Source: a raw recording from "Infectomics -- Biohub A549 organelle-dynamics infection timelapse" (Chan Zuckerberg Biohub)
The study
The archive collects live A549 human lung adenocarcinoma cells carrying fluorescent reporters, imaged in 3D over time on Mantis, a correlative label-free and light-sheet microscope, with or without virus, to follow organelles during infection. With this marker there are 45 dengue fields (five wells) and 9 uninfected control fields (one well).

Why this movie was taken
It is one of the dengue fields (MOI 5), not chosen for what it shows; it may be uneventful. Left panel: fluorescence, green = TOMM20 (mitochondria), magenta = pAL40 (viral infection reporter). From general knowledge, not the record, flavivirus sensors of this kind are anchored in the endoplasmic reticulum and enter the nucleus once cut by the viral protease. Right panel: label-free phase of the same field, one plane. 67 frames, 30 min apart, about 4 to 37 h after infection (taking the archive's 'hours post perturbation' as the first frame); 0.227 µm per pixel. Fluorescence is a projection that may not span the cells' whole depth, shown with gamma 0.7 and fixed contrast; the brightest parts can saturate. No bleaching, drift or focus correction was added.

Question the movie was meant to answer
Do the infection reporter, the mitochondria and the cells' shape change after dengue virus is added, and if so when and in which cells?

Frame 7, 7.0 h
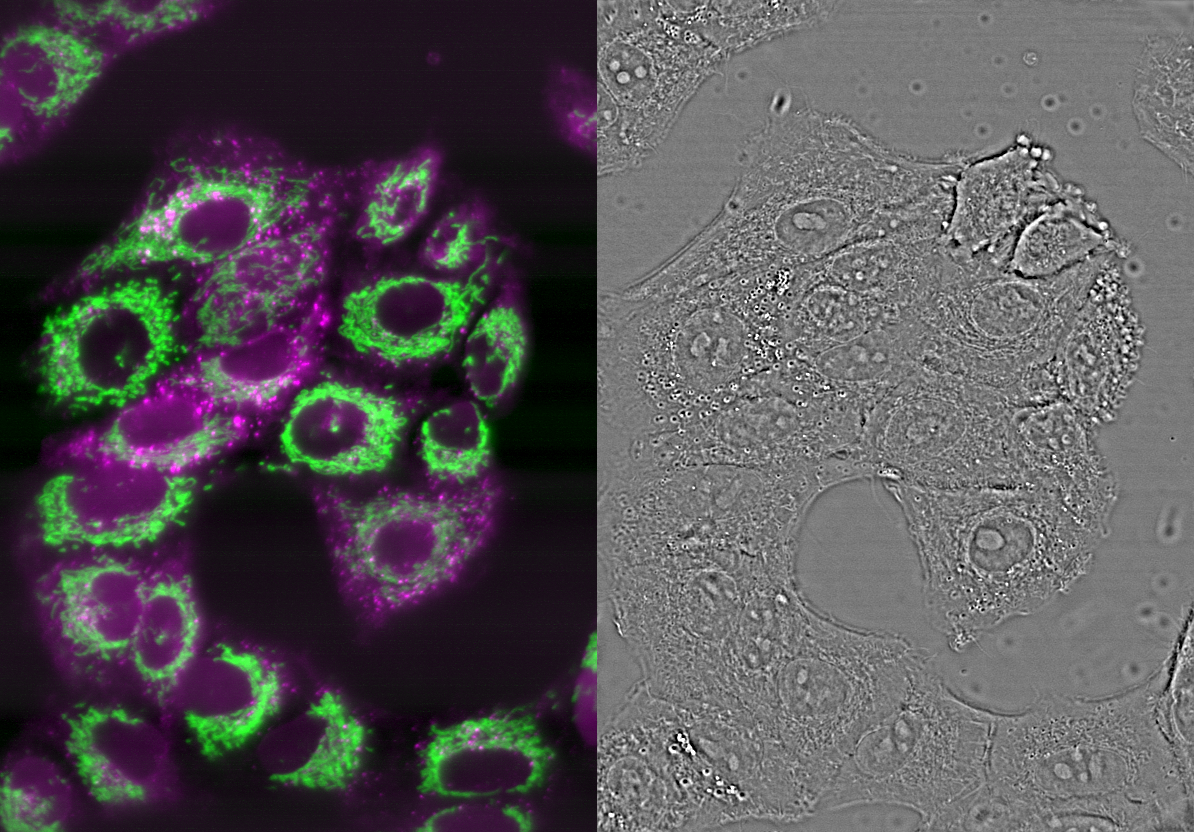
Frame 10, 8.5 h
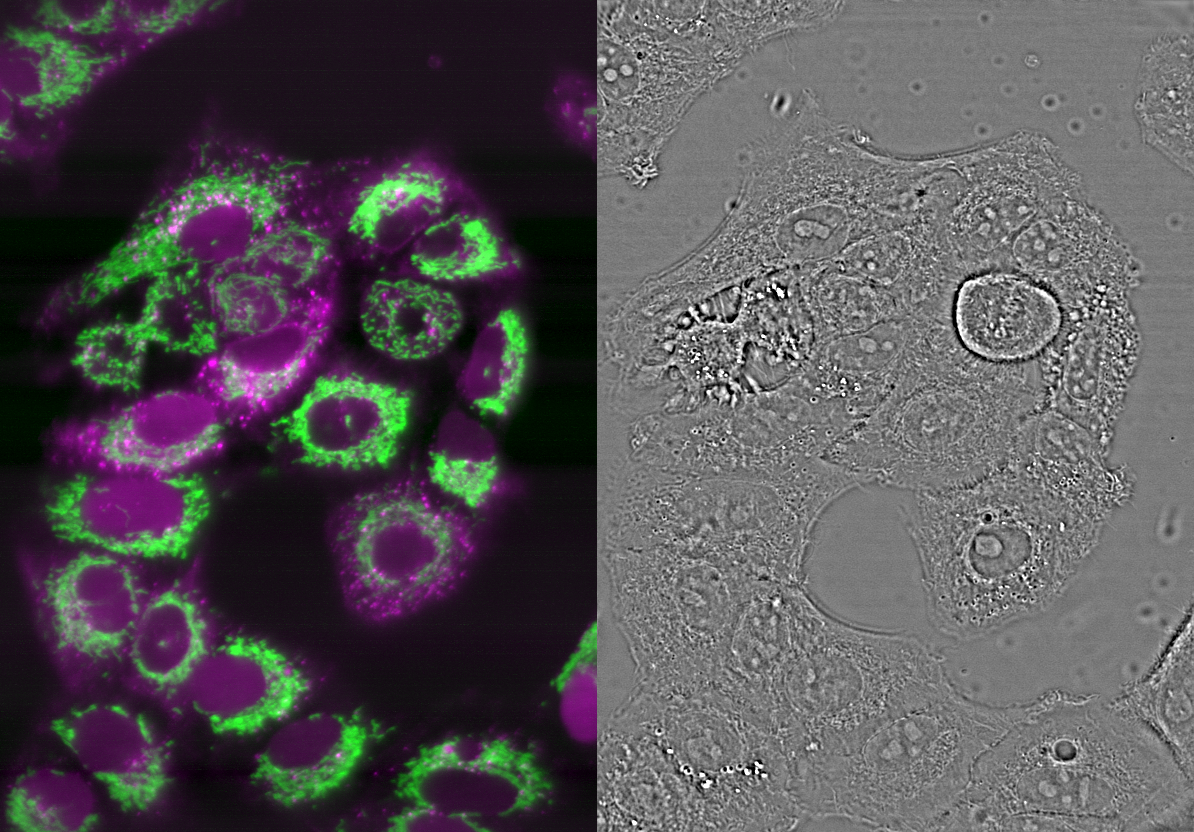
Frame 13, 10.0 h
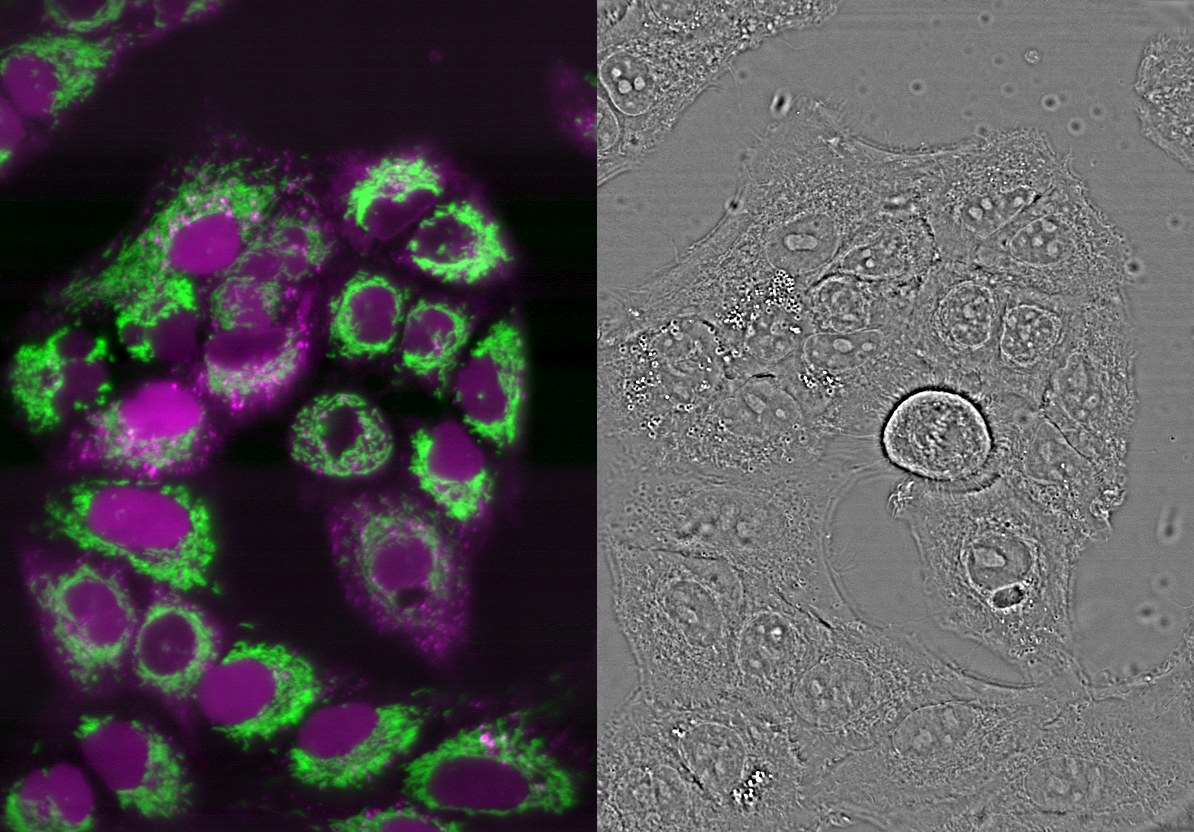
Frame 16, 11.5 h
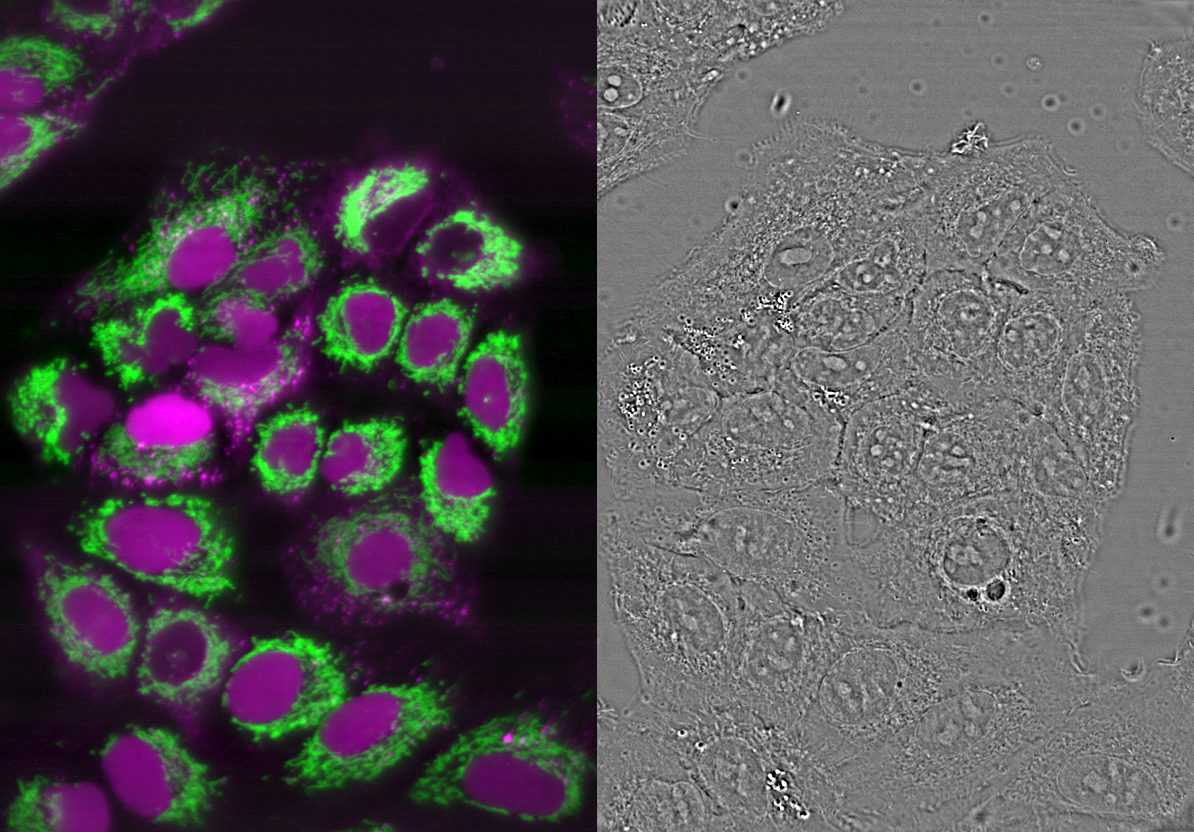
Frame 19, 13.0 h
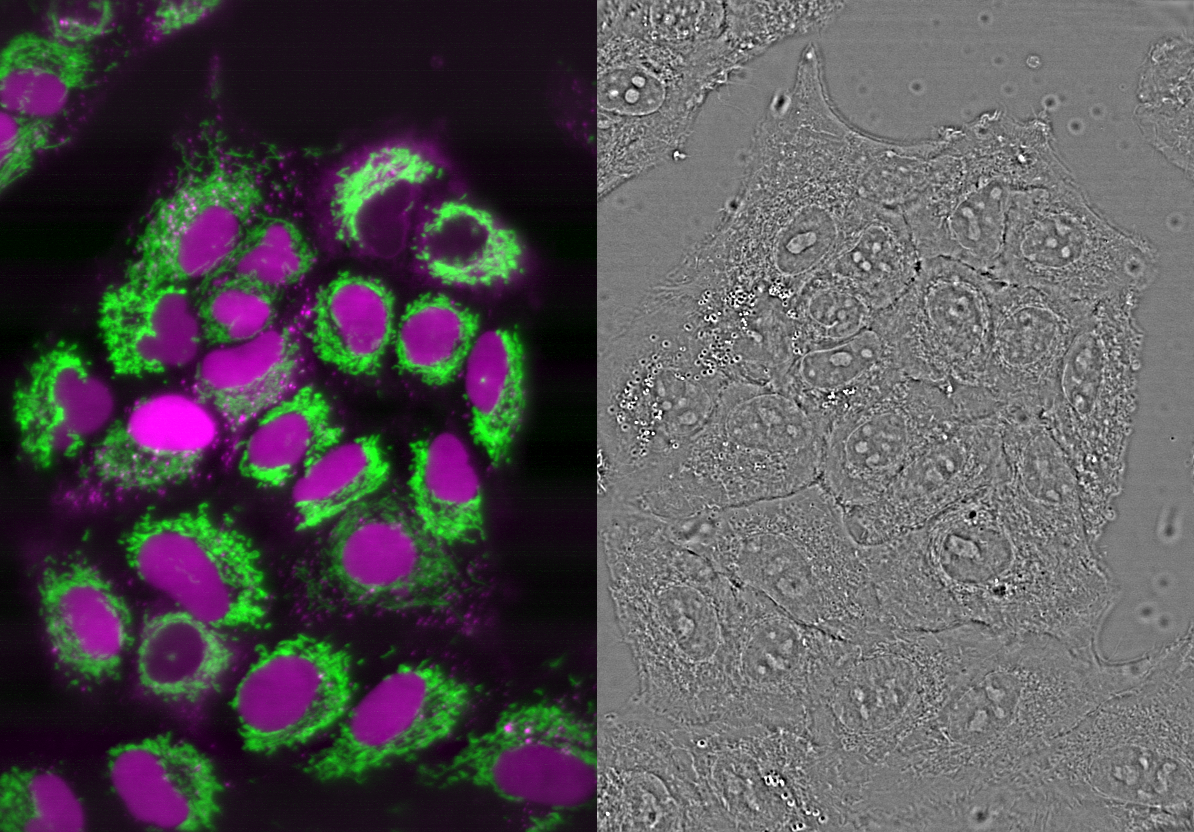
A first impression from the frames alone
Reporter-positive cells complete one division, but the only second-generation division seen is in the dim lineage. Frames: divisions recur until about 24.5 h, and the next clear one is the left dim upper daughter at 35.5 h, about 28 h after its own birth near 7.0 h. The reporter-positive daughters born at 6.5-10.5 h have had a similar or nearly similar time, yet none was seen to divide again by 37 h; some die instead. Inference: viral protease activity may be compatible with a mitosis already committed to, while a full cycle begun after infection stalls. This refines the earlier reading that infection tolerates mitosis. Crowding, slow cycling and the very small number (only one of two dim daughters divides) are alternatives.

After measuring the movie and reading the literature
Movie too short to show infected cells stall
None of ten dengue-infected daughter cells was seen to divide again, but only five of about twenty uninfected daughters did, mostly after 28 hours, so this film ends too early to say whether the virus stops a second round.

The test this claim needs, birth-to-division survival over many dengue and control fields, could not be run. A small version was run and does not support the claim: 0 of 10 reporter-positive daughters divide again in the main field, against 5 of about 20 daughters in two uninfected fields, a difference within chance (log-rank p=0.35, Fisher p=0.14).

The raw description largely holds. Five pairs that become reporter-positive are born between frames 1 and 14; none is seen to divide again by 37 h and three of the ten cells die. One of the two dim upper daughters divides at frames 63-64, about 28 h after birth.

What fails is the comparison. Uninfected A549 cells here also cycle slowly: four of five second divisions come 28.5-32 h after birth and one near 25 h, while fifteen of twenty daughters never divide again on film. Only four of the ten positive daughters are followed to 28.5 h. At the control rate 1.3 divisions would be expected; seeing none has a chance of about 0.28. The single dividing dim daughter sits at the control cycle length, so it does not show its positive neighbours to be late.

The idea that only mitoses already committed to can proceed is weakened, not refuted. Four positive mothers in the main field, undivided since frame 1, divide at frames 31-42, roughly 9-15 h after their reporter became nuclear. One is half of a mirror-image pair at frame 1 and may be newly born, but its birth was not filmed. In well A4 one positive cell goes about 25 h undivided and then enters mitosis. It later shows two nuclei side by side, so cytokinesis may have failed. None of these five had a filmed birth.

Results against my reading: zero of ten against five of twenty points the proposed way; JEV, a related flavivirus, raises the G1 fraction in A549 (PMC5966567); Zika increases abnormal mitoses and progeny death in neural progenitors (PMC5180086). A real slowing keeps about 20%.

Seen are the division times and deaths. Protease activity as a cause, cell-cycle stage and density are untested. Limits: control lineages were tracked by eye, both control fields come from one well, sisters are not independent, and lineages in the other dengue fields were not scored. The projection could hide a rounded cell briefly, but phase images cover that; the short excerpt of the cells' lives is the likely source. No paper comes with the record. The useful outcome is a design note: film for longer.

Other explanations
(a) Dengue delays or blocks a cycle begun after infection (about 20%). For: 0 of 10 against 5 of 20; a related flavivirus raises the G1 fraction in A549 (PMC5966567). Against: only 1.26 divisions expected; four positive mothers in the main movie divide 9-15 h after the reporter turned nuclear; one positive cell in A4 enters mitosis at about 29-31 h after infection. None of these five had a filmed birth, so they do not refute a block in cells born after infection.
(b) Death before the second division (contributes; seen in 3 of 10). Against as the whole cause: 7 of 10 survive undivided.
(c) Crowding. For: the dim daughter that divides lies at the free colony edge. Against: interior control cells divide late, and spaced control daughters stay undivided for 32.5 h. Density was not measured.
(d) Imaging stress slowing all wells. Not testable here.
(e) Missed mitoses. Frames are 30 min apart and rounding lasts about 1-3 frames, but new pairs persist, so unlikely in cells followed to the end; possible in crowded places.

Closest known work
Nearest: PMC5966567 (opened, passages). JEV raises the G1 fraction at 24 h by flow cytometry in infected U87, A549 and BE(2)C cells. Same: flavivirus, A549, arrest idea. Differs: JEV, bulk fixed cells, no lineages or protease reporter. What would be left as new is birth-to-division timing of single dengue-infected cells, which this movie does not establish.
PMC5180086 (opened, passages): ZIKV-infected human neural progenitors, live imaging of at least 500 mitoses per condition; more abnormal mitoses and death of progeny. Differs: virus, cell type, no second-division timing in the passages read.
PMC9640912 (opened, passages): dengue protease-cleaved reporter entering the nucleus of live U2OS cells, not in mock. Same reporter principle; no relevant passage on division found with my search words.
Searches on dengue and the cell cycle or division showed no single-cell dengue lineage study; only titles and openings were seen.

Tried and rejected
Repeated or spliced frames: frame-to-frame difference stays at 16-24 grey levels, no duplicates. Saturation is under 1% of pixels and cannot change division times. Projection and excerpting: the fluorescence projection may miss a rounded cell (several go dim when they round), but phase shows rounding independently and daughters reappear, so it could hide a mitosis for a frame or two but not create the 0 of 10. The 33 h excerpt of the cells' lives is what can produce the effect. Automatic tracking works for isolated bright nuclei, merges neighbours in crowded places and is unusable for dim control nuclei; as a positive check it registers the mitosis in other2 (0.34 to 0.05-0.15, then 0.39), but it lost the main f34 divider as it rounded. Scoring the other dengue fields and zooming on the f34 lineage returned no pictures and is not used.

